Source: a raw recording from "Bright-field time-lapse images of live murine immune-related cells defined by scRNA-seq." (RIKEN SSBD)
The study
The depositors filmed single live mouse cells in bright field, then isolated each with an automated cell picker and assigned its type by single-cell RNA sequencing. One set covers three cell lines (T cell, leukemia, hematopoietic progenitor); another covers primary blood CD4+ T, CD8+ T and B cells.

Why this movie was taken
It is one of many recordings in a collection linking the label-free appearance of live cells to sequencing-defined type; it was not chosen for a particular event and may be uneventful. It shows one cell of the hematopoietic progenitor line, apparently imaged in a mixture of the three lines (inferred from the file name). No treatment or stimulus is recorded; medium, temperature and substrate are unknown. Nikon Ti2-E, 20x objective, one focal plane, no fluorescent marker: grey levels are optical contrast and depend on focus. 30 frames, 1 min apart, 0 to 29 min. The field is a 32 x 32 µm crop, enlarged 4x from 100 x 100 pixels (0.08 µm per pixel as shown), so fine detail is limited. The crop appears re-centred on the cell in each frame, so travel across the dish cannot be read.

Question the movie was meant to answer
What do the shape, outline, size and internal texture of a live cell of this type look like over half an hour, and do they change?

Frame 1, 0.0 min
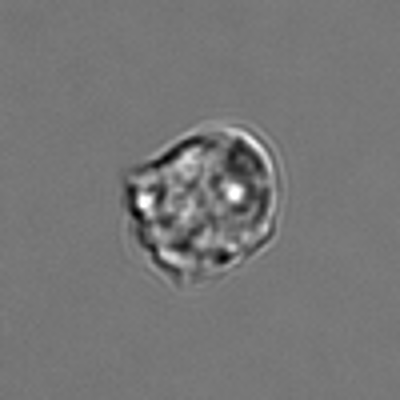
This is a single mouse hematopoietic progenitor-line cell, a blood-forming precursor that normally grows in suspension, dividing under cytokine control. Such cells usually have a large nucleus in a fairly thin cytoplasm packed with mitochondria, vesicles and granules. Beneath the membrane, an actomyosin cortex holds the cell under tension: where it contracts evenly the cell rounds up, and where actin pushes outward or the cortex weakens, the cell forms ruffles, protrusions or blebs. With no recorded stimulus, the film probes this baseline behaviour: how far a living progenitor's outline, size and interior change over half an hour.

At the start the cell is about 12–13 µm across and already polarised rather than round. One side bulges in a smooth arc, as a tense or swelling cortex would, while the opposite side is drawn out into a blunt corner and a second small point, probably actin-based protrusions or sites of weak attachment. The continuous margin and dense, granular interior suggest an intact, living cell. Two highly refractile bodies, one in the corner and one within the rounded part, could be vacuoles, lipid droplets or large granules; bright field cannot tell which. The nucleus has no clear boundary here, and no division furrow is visible. One frame cannot show whether this shape is stable or moving.

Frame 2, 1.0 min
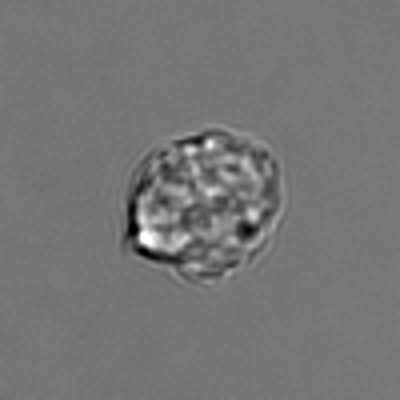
The progenitor's cortex is mechanically active: within a minute the cell has exchanged its lopsided shape for a more compact, rounder one while its width stays near 12 µm. The blunt corner and second point are gone from their earlier positions. A new, shallower corner now backs a thick refractile patch between them, and low bulges stand out on the two flanks. The most likely cause is actomyosin contraction drawing in some parts of the edge while actin or cytoplasmic pressure pushes out others, with weak adhesion letting the outline change this quickly. The bulges could be ruffles or small blebs.

The interior has changed just as much. The refractile body in the rounded part is no longer visible, and the granular pattern cannot be matched point for point. Organelles may have been carried by cytoplasmic flow, but a loosely held cell that rolled or shifted in focus would look similar, and could explain some of the outline change too. The continuous margin still suggests an intact cell.

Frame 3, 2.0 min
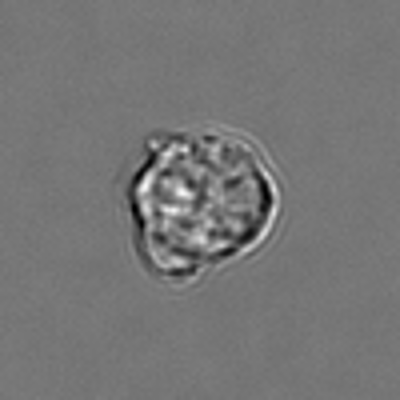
The progenitor keeps remodelling its edge, replacing the last minute's shallow corner with a broad lobe on the neighbouring flank. The lobe either grew from the low bulge there or formed anew. A notch marks one side of its base, and a dark line continues the main body's curve across it. This could be cortex left behind as the membrane bulged outward, as in a bleb, or simply a fold seen edge-on. A knob about 1 µm wide, perhaps a small bleb or the remnant of a retracting protrusion, also projects from the margin.

Away from these, the far side now has a smooth, sharply defined arc, consistent with an evenly tense cortex. Overall width remains near 11–12 µm, so the cell is redistributing its contents rather than clearly swelling or shrinking. The corner's refractile patch and the dark body near the far edge are no longer recognisable; they may have moved with the cytoplasm, but rolling or refocusing remains possible. In other cells, blebs form and retract within a minute or two, so whole cycles could fall between frames.

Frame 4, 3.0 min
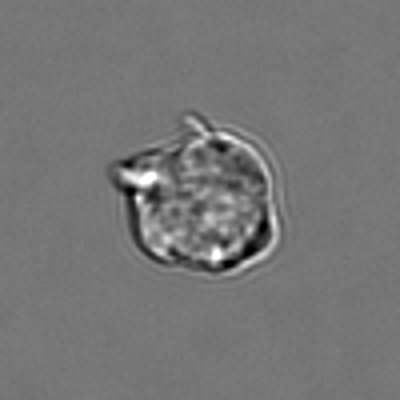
The progenitor is now extending two unlike protrusions, so its surface is probably shaped by actin as well as by the pressure and contraction that form blebs. A straight finger about 2 µm long and under 1 µm wide juts from the margin. Its shape suggests an actin bundle, as in a filopodium, though a retraction fibre or a drawn-out version of the earlier knob is possible. On the adjacent flank, the cell tapers into a broad, blunt point holding a strongly refractile patch, perhaps organelles carried in or simply thick cytoplasm.

Meanwhile the last minute's lobe has flattened into a smooth flank and its notch is gone, while the opposite side swells in a shallow bulge beyond a darker inner band. The body remains about 11–12 µm across. In-plane turning of an unchanging shape would not fit: the knob and lobe would need to turn through different angles to become the finger and point. Genuine deformation is therefore likely, although out-of-plane rolling may contribute.

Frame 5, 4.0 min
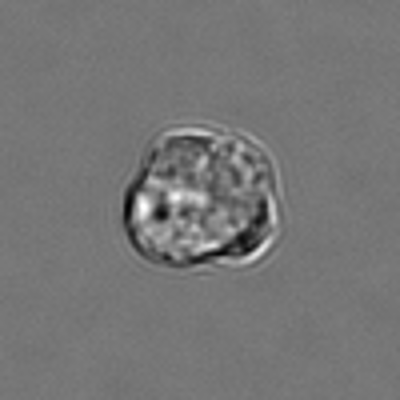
The progenitor has withdrawn both protrusions within a minute, returning to a compact form about 12 µm across. The finger is gone and the blunt point has been replaced by a rounded flank, so neither was a lasting attachment or a stable leading edge. Actin disassembly and myosin pulling probably drew them in, though the finger could simply have left the focal plane. A refractile patch with a dark spot beside it lies just inside the former point, perhaps its contents carried back into the body.

The flank between the two protrusions now swells into a broad, smooth lobe set off by shallow indentations, as if cytoplasm displaced by contraction had pushed out a weaker stretch of cortex. The opposite bulge and its dark inner band have stayed in place, with a sharper crease at one end. That continuity argues against wholesale rolling as the main cause. Its survival for a minute does not separate a bleb from a ruffle: in blebbing cells a bleb expands for about 10–30 seconds and takes another 1–2 minutes to retract [PMC4632591], so one bleb could span both frames.

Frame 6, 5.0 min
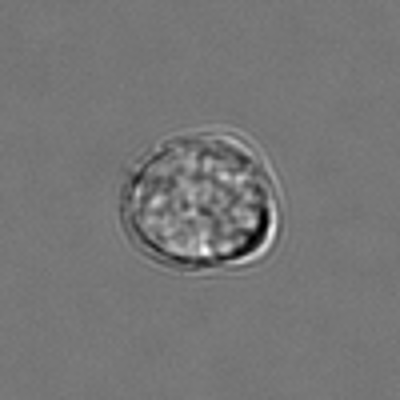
The progenitor has rounded up: the broad lobe has been absorbed and its flanking indentations smoothed out, leaving an oval about a tenth longer than wide and still about 11–12 µm across. Drawing in a lobe without obvious shrinkage in this plane fits a cortex that has re-formed beneath the bulging membrane and, with myosin, now pulls more evenly around the cell.

Surface activity has not stopped. On the flank that held the blunt point at minute 3, the margin is broken over a short stretch, with faint specks just outside it, perhaps membrane beginning to ruffle or fine fibres left as the edge was pulled in.

The opposite bulge remains in place for a third frame, but its junction with the body is smoother and its inner dark band has tightened into a crisp crescent. It is probably being drawn in, though a change in cell tilt or focus could also sharpen it.

The refractile patch and dark spot have given way to finer, more even granularity. Their loss together with the lobed shape suggests they were partly lensing by the folded surface, weakening my earlier reading of them as transported contents.

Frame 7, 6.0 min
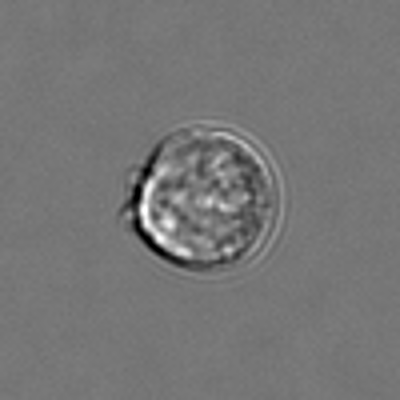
The progenitor has rounded up further, absorbing most of the bulge that had persisted since minute 3. Its smooth arc now continues where the bulge and dark crescent were, and the body is close to circular at about 12 µm across. This supports the earlier idea that the bulge was being drawn in, probably as contractile cortex re-formed beneath it. Its span of two to just under four minutes is near that of a slower bleb, since in blebbing cells the retraction alone takes 1–2 minutes [PMC4632591], but a ruffle could last as long.

The opposite flank is not quiet. It has flattened, and where its margin was broken a minute ago it now carries a spike about 1 µm long beside a faint, small loop of membrane. These could be new actin-based microspikes and a ruffle, or retraction fibres left as that edge pulled inward; no lasting attachment is shown. The cell therefore has a smooth side and an irregular side, but one frame cannot establish a front and rear. The strong paired band along the flattened edge may reflect a steeper surface or a cell tilt, rather than thickened cortex.

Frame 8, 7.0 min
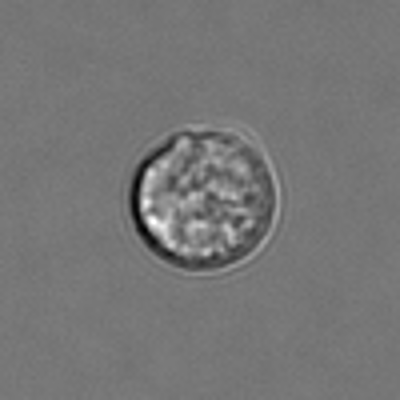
The progenitor has cleared the spike and membrane loop from its irregular flank, and that flank now bows outward in a smooth arc. Like the finger at minute 3, these extensions left the outline within a minute, probably because their actin disassembled or was pulled into the cortex. Neither held the cell in a drawn-out shape. The smooth side therefore did not mark a lasting polarity, and an almost circular body about 12 µm across again suggests fairly even cortical tension.

Rounding is still incomplete: a low knob about 1 µm wide, with a shallow dip beside it, now interrupts the margin at one end of the formerly flattened flank. It could be a small bleb, a new ruffle or a fold left as the edge was drawn in.

The granules form a finer, crisper mottling, while the double rim opposite has mostly become single. Both changes could reflect a slight tilt or refocusing, which could also have hidden the spike, so they do not establish that organelles moved.

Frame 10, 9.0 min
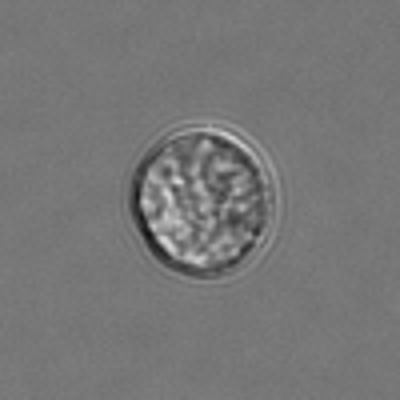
The progenitor has completed the rounding left unfinished at minute 7. The small knob and its dip vanished by minute 8, and the margin there has stayed smooth since, so the knob was another short-lived bleb, ruffle or fold. Two minutes without a new finger or lobe suggest that protrusion has subsided and cortical tension is now spread fairly evenly. The cell remains about 12 µm across. One flank is slightly straightened, so tension is not perfectly uniform.

On the side opposite that flank, a thin, granule-free band now separates the dark inner margin from the outermost line. It could be a shallow cap of clear cytoplasm, where membrane has lifted off the cortex, but the concentric fringes make a focus or tilt effect at least as likely.

Inside, rounded spots at minute 8 gave way to winding streaks, probably organelles shifting or a different focal slice. Cells also round up for mitosis, but no aligned chromosome plate or furrow is visible, so a mechanically quiet phase remains the simpler reading.

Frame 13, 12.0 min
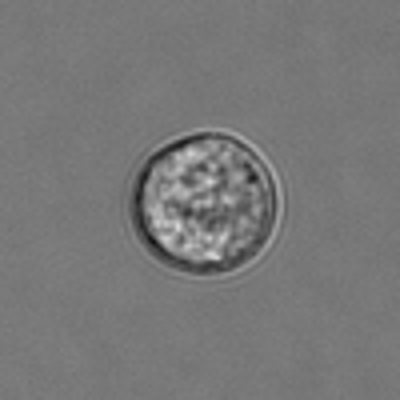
The progenitor stays in its quiet, rounded state and is at its roundest so far, with its outline departing from a circle by only about 0.1 µm, about 12 µm across and with no large lobe or finger in any frame. This lengthening calm suggests that cortical tension still outweighs protrusion. The surface is not inert: at minute 11 a refractile speck under 1 µm wide interrupted the margin, where only a faint break had been visible a minute earlier, and by minute 12 the edge had closed over it. It was probably a tiny bleb or membrane fold.

The straightened flank has rounded out while a neighbouring stretch has flattened, so local tension may have shifted or the cell turned slightly. The clear band seen at minute 9 lasted through minute 11, then thinned to a narrow rim as the cap settled or the focus changed.

Between minutes 10 and 11 part of the granular pattern recurs after a turn of about 25°, though only just better than chance, so the cell may have turned a little in place. By minute 12 the match is lost, and the dark spots cannot be followed as one organelle. Still no chromosome plate or furrow supports mitotic rounding.

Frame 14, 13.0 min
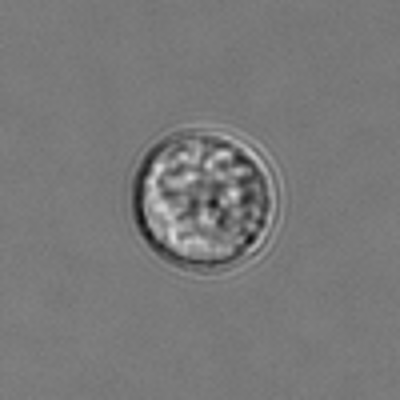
The progenitor remains in its quiet, rounded state, and its outline is now more even than a minute ago. The stretch that had flattened by minute 12 bows outward again, leaving an almost circular cell about 12 µm across with no finger, lobe or furrow. Such a brief flattening fits a small, local fluctuation in cortical tension, or a slight turn of a loosely held cell, better than the start of a new protrusion.

The pale band outside the dark inner margin has widened again along one side, just as the interior shifted from fine mottling to coarser patches and the outer fringes spread. These joint changes favour a small change in focus or tilt, so the band's thinning at minute 12 is now weak evidence for a settling cytoplasmic cap.

Dark spots now lie near the centre and at the edge, away from minute 12's most conspicuous spot. Organelles probably keep shifting, but rolling or refocusing could bring different ones into view.

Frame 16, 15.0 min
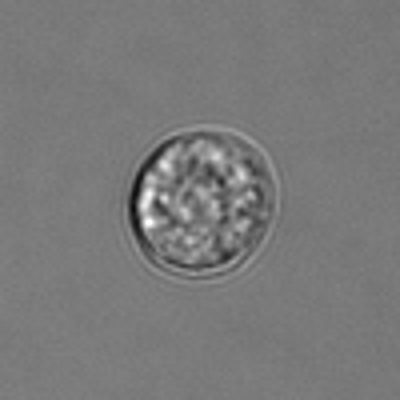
The progenitor stays rounded and about 12 µm across, but small deformations keep crossing its surface, so the quiet phase still looks like a shifting balance of tension rather than a rigid shell. At minute 14, the dark margin was interrupted at two nearly opposite points. Both breaks had closed by minute 15 without drawing the cell inward, so they were probably shallow folds or small tension fluctuations, not the start of a division furrow. The body is now slightly oval, with two opposing flanks a little flattened.

The pale band has faded from its earlier flank, where a grey, granule-poor rim now lies, and a similar band follows a neighbouring part of the edge. A cap of clear cytoplasm could have shifted around the cortex, but a slight roll or tilt is at least as likely.

Bright granules gather beneath one margin, and darker spots partly ring a finer-textured centre. This could reflect organelles around the nucleus, though no nuclear boundary confirms it.

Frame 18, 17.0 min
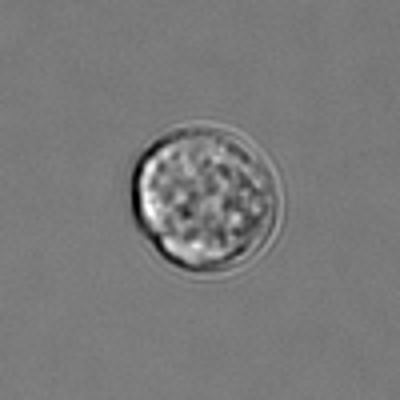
The progenitor's surface has become uneven again, so its quiet phase may be giving way to renewed local bulging and contraction. At minute 16 one flank flattened almost straight, while the neighbouring stretch bulged as a shallow cap beyond the dark inner margin. The cell was then about a tenth longer than wide, and its outline about as uneven as at minute 4, though without a finger or large lobe. By minute 17 the flattened flank had rounded out and most of the elongation was gone, but a notch had formed about a quarter-turn away. The notch bounds a low, smooth lobe with few granules beneath its edge. Such a lobe fits a small bleb, where cytoplasm flows in ahead of larger organelles under a locally weakened cortex. A contracting band of cortex or a fold is also possible.

The cap persists as a pale rim outside a short dark inner band, which slightly strengthens the case for a real clear-cytoplasm cap, although tilt remains possible. The notch is one-sided and the slight elongation eased as it formed, so division is not indicated. The granules have rearranged too much to trace individually.

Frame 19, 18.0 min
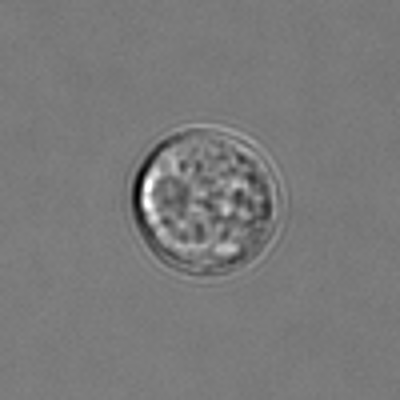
The progenitor has smoothed away the notch within a minute and is again almost circular, still about 12 µm across. The one-sided notch was therefore probably a brief fold or local contraction that relaxed, rather than the start of a furrow. My suggestion at minute 17 that the quiet phase might be ending now looks premature.

The low lobe has not simply been drawn in. Along that flank the margin has split into two faint dark lines with a granule-poor band between them, and the bright granular border lies farther inside. A shallow bleb spreading into a cap of clear cytoplasm would look like this, but so would a tilt that shows the curved surface edge-on.

Under the neighbouring margin, a smooth grey, rounded area about 3 µm wide has appeared, with a smaller oval beside it. They could be vacuoles or organelle-free cytoplasm newly in focus; the larger one seems too small to be the whole nucleus.

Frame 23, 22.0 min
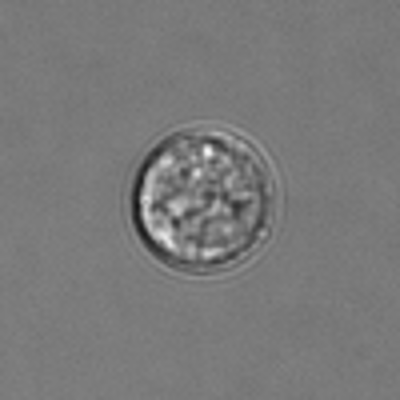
The progenitor keeps its quiet form for four more minutes, about 12 µm across and at most about a tenth longer than wide, with no finger, large lobe or furrow. Tension in its cortex therefore probably still exceeds local protrusive forces. The surface remains slightly active: at minute 21 one flank is a little angular, and by minute 22 a refractile speck under 1 µm wide sits on the margin there, perhaps a tiny bleb or fold. Beside it, a granule-poor rim lies outside a darker inner band, as in earlier possible clear-cytoplasm caps.

The smooth, 3 µm area has no clear counterpart by minute 19, so minute 18 may have caught only a passing focal slice rather than a stable vacuole. From minute 20 to 22, however, part of the interior can be followed. Paired bright granules beneath one margin and dark spots in the body recur together at minute 21 after a turn of nearly 20°, and part of that pattern holds its place to minute 22. The cell, or its contents as a body, therefore turned slightly in place and then stopped, while individual granules shifted or changed focus. Weak adhesion would allow such turning; cytoplasmic crowding and the cytoskeleton would keep neighbouring organelles together.

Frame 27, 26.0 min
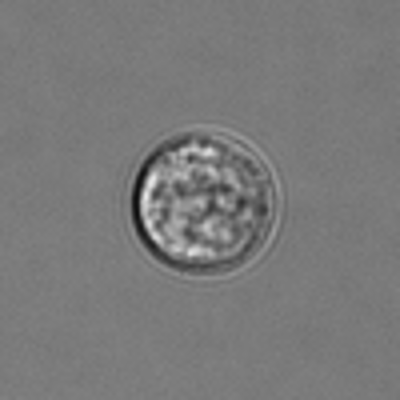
The progenitor keeps its cortex in the same tense, quiet state, staying close to circular and about 12 µm across, with no finger, large lobe or furrow. The refractile speck left the margin by minute 23, so it was probably another short-lived bleb or fold. Small deformations follow: a shallow break in the margin at minute 24, and a smooth, granule-poor crescent that lies under another stretch at minute 23, is narrower at minute 24, widens at minute 25 and thins to a narrow rim by minute 26. The crescent could be clear cytoplasm filling a low bleb before the cortex re-formed and drew it in. However, these pale rims keep appearing opposite a persistently thick, dark edge, so uneven illumination or tilt may exaggerate them, and that asymmetry is weak evidence of cell polarity.

Inside, much of the granular pattern of minute 22, including a bright granule beside a dark spot, recurs at minute 23 after a turn of about 12°. The pattern of minute 24 also recurs at minute 26 almost unturned, although at minute 25 it appears turned by some 30°. The cell, or its contents as a body, therefore seems to rock gently in place. Single granules are still lost within a minute or two, through local movement, tilt or refocusing.

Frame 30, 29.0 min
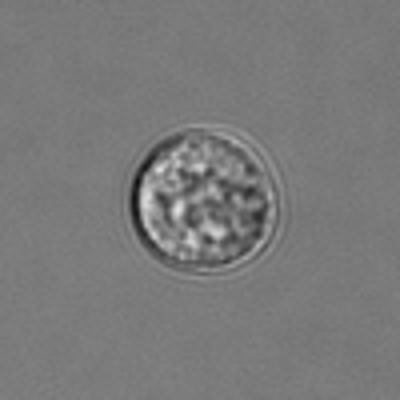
The progenitor ends the film still rounded, about 12 µm across, with no new finger, lobe or furrow, so its cortex probably remains fairly evenly tense. A refractile speck under 1 µm long sits on the margin at minute 27 and is gone by minute 28, probably one more tiny bleb or fold. The narrow granule-poor rim left at minute 26 recedes as dark, granular material comes to lie against that margin by minute 29. Organelles may have refilled a low cap, though the changing edge fringes make tilt or refocusing equally plausible.

The interior first keeps part of its pattern, recurring at minute 27 after a turn of about 15°, with a dark loop about 2 µm wide under the margin and a short dark slit. Both give way to scattered spots at minute 28, then to a different mottling. No turn within the plane brings these later patterns together, so stirring, out-of-plane rolling and focus remain inseparable here.

Overall, the cell moved from rapid reshaping in the first six minutes to about twenty minutes of near-roundness. Its outline encloses roughly 8% less area than in the first five minutes, as expected when lobes and corners are drawn in; this does not show a loss of volume. Whether this was settling after handling or ordinary fluctuation is unknown. Mitotic rounding remains unsupported, but this resolution cannot rule it out.

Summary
The progenitor's outline probably reflects a balance between its contractile actomyosin cortex, which rounds it, and actin growth or cytoplasmic pressure, which pushes the surface outward. From 0 to 4 min protrusion was prominent: the cell replaced a blunt corner with lobes, a short finger and a tapered point, most changing within a minute, although one bulge persisted from 3 to 5 min. At 5–6 min it absorbed its large lobe and most of that bulge, which suggests that cortical tension had become more even. A spike and membrane loop at 6 min and a knob at 7 min were the last clear projections before the margin became smooth at 8–9 min.

The cell then stayed nearly round to 29 min, about 11–12 µm across, and was roundest at 10–12 min. Its main relapse was at 14–17 min, when the outline became slightly oval, flattened on one flank beside a shallow cap at 16 min, and notched on another at 17 min. Specks at 11, 22 and 27 min each left the margin within about a minute. The granular interior kept changing, but between 20 and 27 min parts of it recurred after turns of up to about 30°, as if the cell, or its contents as a body, rocked in place. No division or loss of the continuous margin was seen.

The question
The movie answers this partly. Outline changes are clear: the cell is angular or lobed at 0–4 min, rounds at 5–8 min and remains near circular from 9 to 29 min, apart from the brief unevenness at 14–17 min and a slight oval at 20–22 min. Width stays near 11–12 µm. The area inside the outline falls by roughly 8% from the first five minutes to the last six, as expected from drawing in lobes and corners, but one focal plane cannot establish constant volume. Texture is densely granular throughout. Before 10 min no turn within the plane matches one minute's pattern to the next; later some pairs match, so turning in place is part of the change, and organelle movement, out-of-plane rolling and refocusing share the rest. No nucleus is resolved.

One cell cannot show what is typical. Of three other cells of this line in the same collection, one stayed round or slightly angular throughout and two, both larger, kept extending lobes to the last minutes. A leukemia-line cell also pushed out lobes and tapered points, so neither rounding nor protrusion by itself identifies the type.

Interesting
1. The cell passed from rapid reshaping to lasting roundness at about 5–9 min. This could be recovery from handling, loss of weak attachment, a motility pause or entry into mitosis. In adherent cells, partial loss of adhesion is enough to trigger actomyosin-dependent rounding in interphase [PMC10165398]. Settling that all cells share is not the whole story, because two other progenitors protruded for the full half hour. I am confident of the change, but not its cause. Longer films of many cells with F-actin, myosin and DNA reporters, with and without recent handling, would help separate these.

2. Granule-poor rims recur, often opposite a thick dark edge, as at 9 and 17 min. They could be clear cytoplasm in shallow blebs, but from 6 min that edge stays on the same side even when the interior turns. Another progenitor from the same plate has shading in nearly the same direction throughout. Uneven illumination is therefore the likelier source of the edge, and confidence that the rims are blebs is low. Membrane and cortical-actin imaging in three dimensions, plus rotated illumination, would test this.

3. Internal texture usually changes beyond recognition within a minute, even while the outline is steady; the same held in two other progenitors. The partial matches at 20–27 min, with turns that reverse, suggest gentle rocking of a loosely held cell, though a rotating interior under a still cortex would look similar. Confidence in the turning is moderate and in active stirring low. Organelle tracking against surface beads, with and without ATP depletion, would separate them.

